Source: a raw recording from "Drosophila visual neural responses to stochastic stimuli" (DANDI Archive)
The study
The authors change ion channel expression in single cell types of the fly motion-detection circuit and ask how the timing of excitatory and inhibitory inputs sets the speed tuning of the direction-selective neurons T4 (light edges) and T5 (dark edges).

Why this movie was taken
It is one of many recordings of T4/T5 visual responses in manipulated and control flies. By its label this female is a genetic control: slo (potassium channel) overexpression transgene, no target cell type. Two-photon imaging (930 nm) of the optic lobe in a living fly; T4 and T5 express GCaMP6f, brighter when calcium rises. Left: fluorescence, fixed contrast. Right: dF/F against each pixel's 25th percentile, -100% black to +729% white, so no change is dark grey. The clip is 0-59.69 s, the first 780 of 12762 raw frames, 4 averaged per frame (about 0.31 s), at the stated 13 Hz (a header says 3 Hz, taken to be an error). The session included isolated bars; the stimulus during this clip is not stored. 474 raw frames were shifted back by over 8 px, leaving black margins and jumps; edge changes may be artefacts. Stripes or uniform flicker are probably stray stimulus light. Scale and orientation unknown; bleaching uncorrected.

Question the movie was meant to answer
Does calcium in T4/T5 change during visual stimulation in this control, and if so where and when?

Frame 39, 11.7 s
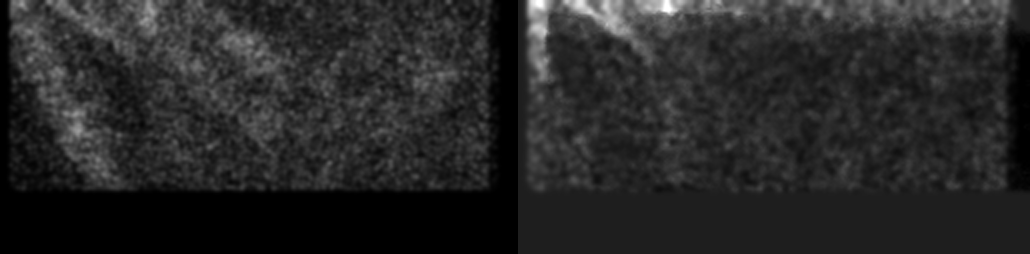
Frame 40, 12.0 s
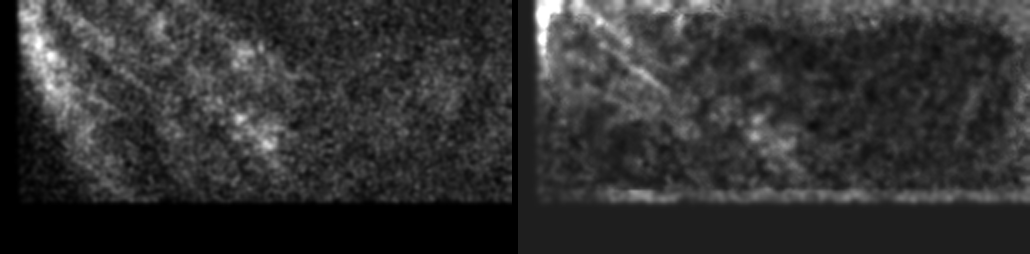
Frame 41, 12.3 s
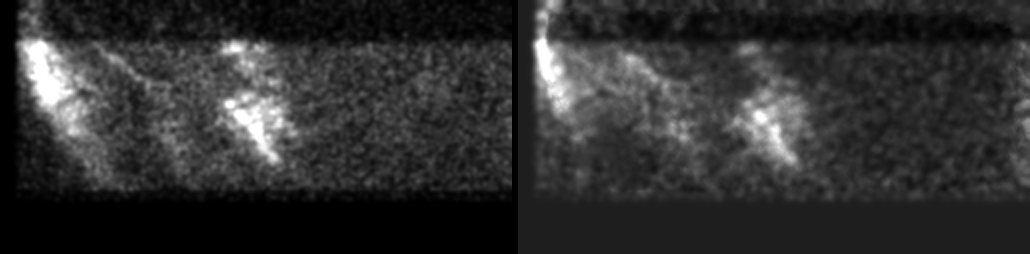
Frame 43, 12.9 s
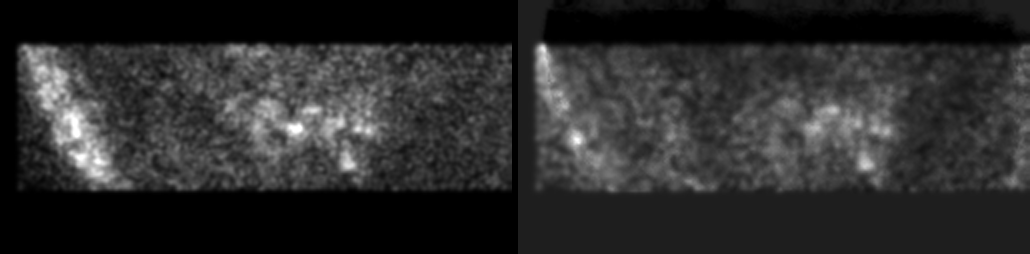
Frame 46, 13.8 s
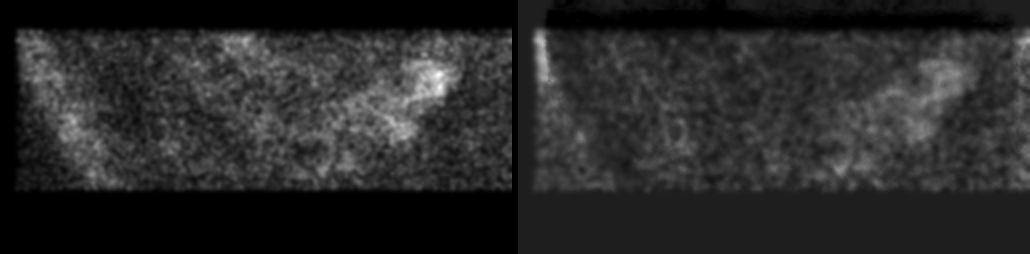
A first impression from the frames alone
Episodes fit one clock of about 12 s with a direction-dependent delay: outward late, inward early. The notes call the sweeps recurrent, but their spacing has a finer structure. Outward sweeps begin at about 12.0 and 24.0 s, and inward sweeps at about 32.9 and 45.5 s, so each same-direction pair is about 12 s apart while the outward-to-inward gap is only about 9 s. Screen light starts to rise at about 8.6 and 57.2 s, which is 48.6 s apart, or four periods of about 12.15 s. On that grid (8.6, 20.8, 32.9, 45.1, 57.2 s), outward sweeps start about 3.3 s after a tick and inward sweeps within about 0.5 s. An edge crossing the same screen in opposite directions would give such mirrored delays, because it reaches the imaged columns late in one direction and early in the other. The order would then be light outward, dark outward, light inward, dark inward. This recovers a likely trial structure although no stimulus is stored. One weak point is that the second light change was noted near 22 s, not 20.8 s. The times come from the frames; the grid and trial order are inference.

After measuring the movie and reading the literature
Edge sweeps keep a fixed 12-second stimulus schedule
In six of six flies, waves of activity in motion-detecting neurons came at the same times, with light and dark waves about 12 seconds apart in each direction, as expected if edges crossed the screen one way and then the other, so the clock most likely belongs to the stimulus and not to the brain.

T4 and T5 neurons map visual space onto the tissue, so an edge crossing the screen should light up the neuropil as a travelling band. Four such bands occur in this clip: two run left to right in the image (outward), then two run back.

What remains untested comes first. The stimulus file and the paper's Methods could not be read, the clip ends before a second cycle can be followed, and the moments when the screen begins to darken are too loosely fixed to serve as independent ticks: 17-22 s and 41-46 s when flies are resampled.

The first reader's spacing is correct. In the main movie the second outward band follows the first by a median of 12.26 s and the second inward band follows by 12.24 s, while the reversal takes only about 9.5 s. Across six flies, 168 of 192 strip pairs fall within 0.5 s of 12.2 s; one fly, 15982359, does poorly for outward bands, 7 of 15.

The mirrored-delay explanation predicts that outward plus inward arrival time is the same at every position. The sum varies less along the image than the difference in 12 of 12 fly and polarity pairs, although a small drift remains in four, and two slopes of inward on outward time depart from -1. Dark edges in two flies are noisy.

Stray light gives polarity: the background climbs with bands one and three and is lower after two and four. Its rises are 24.7 and 24.2 s apart. If delays did not depend on direction they should be about 22 and 26.5 s apart; no fly of six fits that better. Together with the 12.2 s interval this makes four equal epochs the simplest schedule, assuming light and dark edges take equal time to cross. The reader's worry about a light change at 22 s is eased: the main movie's fall fits an onset of 20.5-20.7 s.

All five other movies, four controls and one Mi1-slo fly, show the same four bands at the same times. An intrinsic rhythm would not do this. Frame averaging and motion correction could blur times by about 0.3 s and cause edge changes, but could not create bands common to six recordings, three of which list no large shifts. Taking an excerpt limits the test to one cycle.

Inferred: edges cross in about 5.5-6 s, the screen then holds for about 6 s, and inward edges reach the imaged columns early.

Full-screen light and dark edges, and receptive-field position from response time, are established for these cells (PMC8769539). The finding is real and explained, but it describes a protocol and known retinotopy. Only the reconstructed schedule is left as new.

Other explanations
1. Unequal epochs with delays that do not depend on direction, so 12-9.5-12 s is the true schedule. Predicts light rises about 22 then 26.5 s apart; measured 24.7 and 24.2 s (0 of 6 flies fit it better), and the gap changes with column. About 4%. Caveat: rise onsets mix stray light with out-of-focus calcium.
2. Mirrored edges, but light and dark epochs of somewhat different length. Not excluded, because fall onsets are loose. About 5%; it changes the even grid only.
3. Spontaneous waves with a 12 s rhythm. Against: the same times in 6 of 6 flies, with matching light changes. Under 1%.
4. Motion correction or brain movement. For: 474 shifted raw frames in the main movie. Against: three of the six movies list no large shifts and show the same sweeps. Under 1%.
5. Stray light alone. Against: sweeps are bright local patches moving through tissue, and dark sweeps occur while the background falls. Under 1%.
6. Very wide bars and not edges: same light profile, not separable here; the timing claim would stand. A few percent.

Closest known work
Nearest: PMC8769539 (opened in passages). GCaMP6f in T4/T5 axon terminals, ON and OFF edges at 20 deg/s across the full screen in four or eight directions; edge responses identify T4/T5 terminals, and receptive-field centres are located from response traces with a correction for response delay. Same: full-screen light and dark edges, position read from response time, retinotopic map. Differs: known pseudo-random stimuli there; a fixed sequence recovered from the images here. Left as new: only the reconstructed schedule of this undocumented clip.
PMC13211874 (opened in passages): edges in four directions identify T4/T5 terminals; the question differs.
PMC5047565 (opened in passages): T4/T5 terminals form topographic maps in the lobula plate; gratings, no edge timing found in the passages read.
PMC5582866 (not opened, abstract only): T4 responds to ON and T5 to OFF motion.
PMC9474608 (source; could not be opened).

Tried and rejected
Stray-light fall onsets as independent ticks: rejected after resampling flies and widening the windows; my earlier five-onset grid overstated their precision. The original rise2 window hit its 33.25 s bound in four flies; widening it moved the median onset from 32.75 to 33.1 s and left the rise spacings at 24.7 and 24.3 s. The 5th percentile of all pixels failed in 15982398, where margin frames drive it to zero. Darkest-block crossing times are contaminated by calcium peaks in several movies. The next sweep near 60.6 s could not be tested; only the repeat of the early rise at 57-59.7 s was checked. Edge speed in degrees was not derived because screen size is unknown.

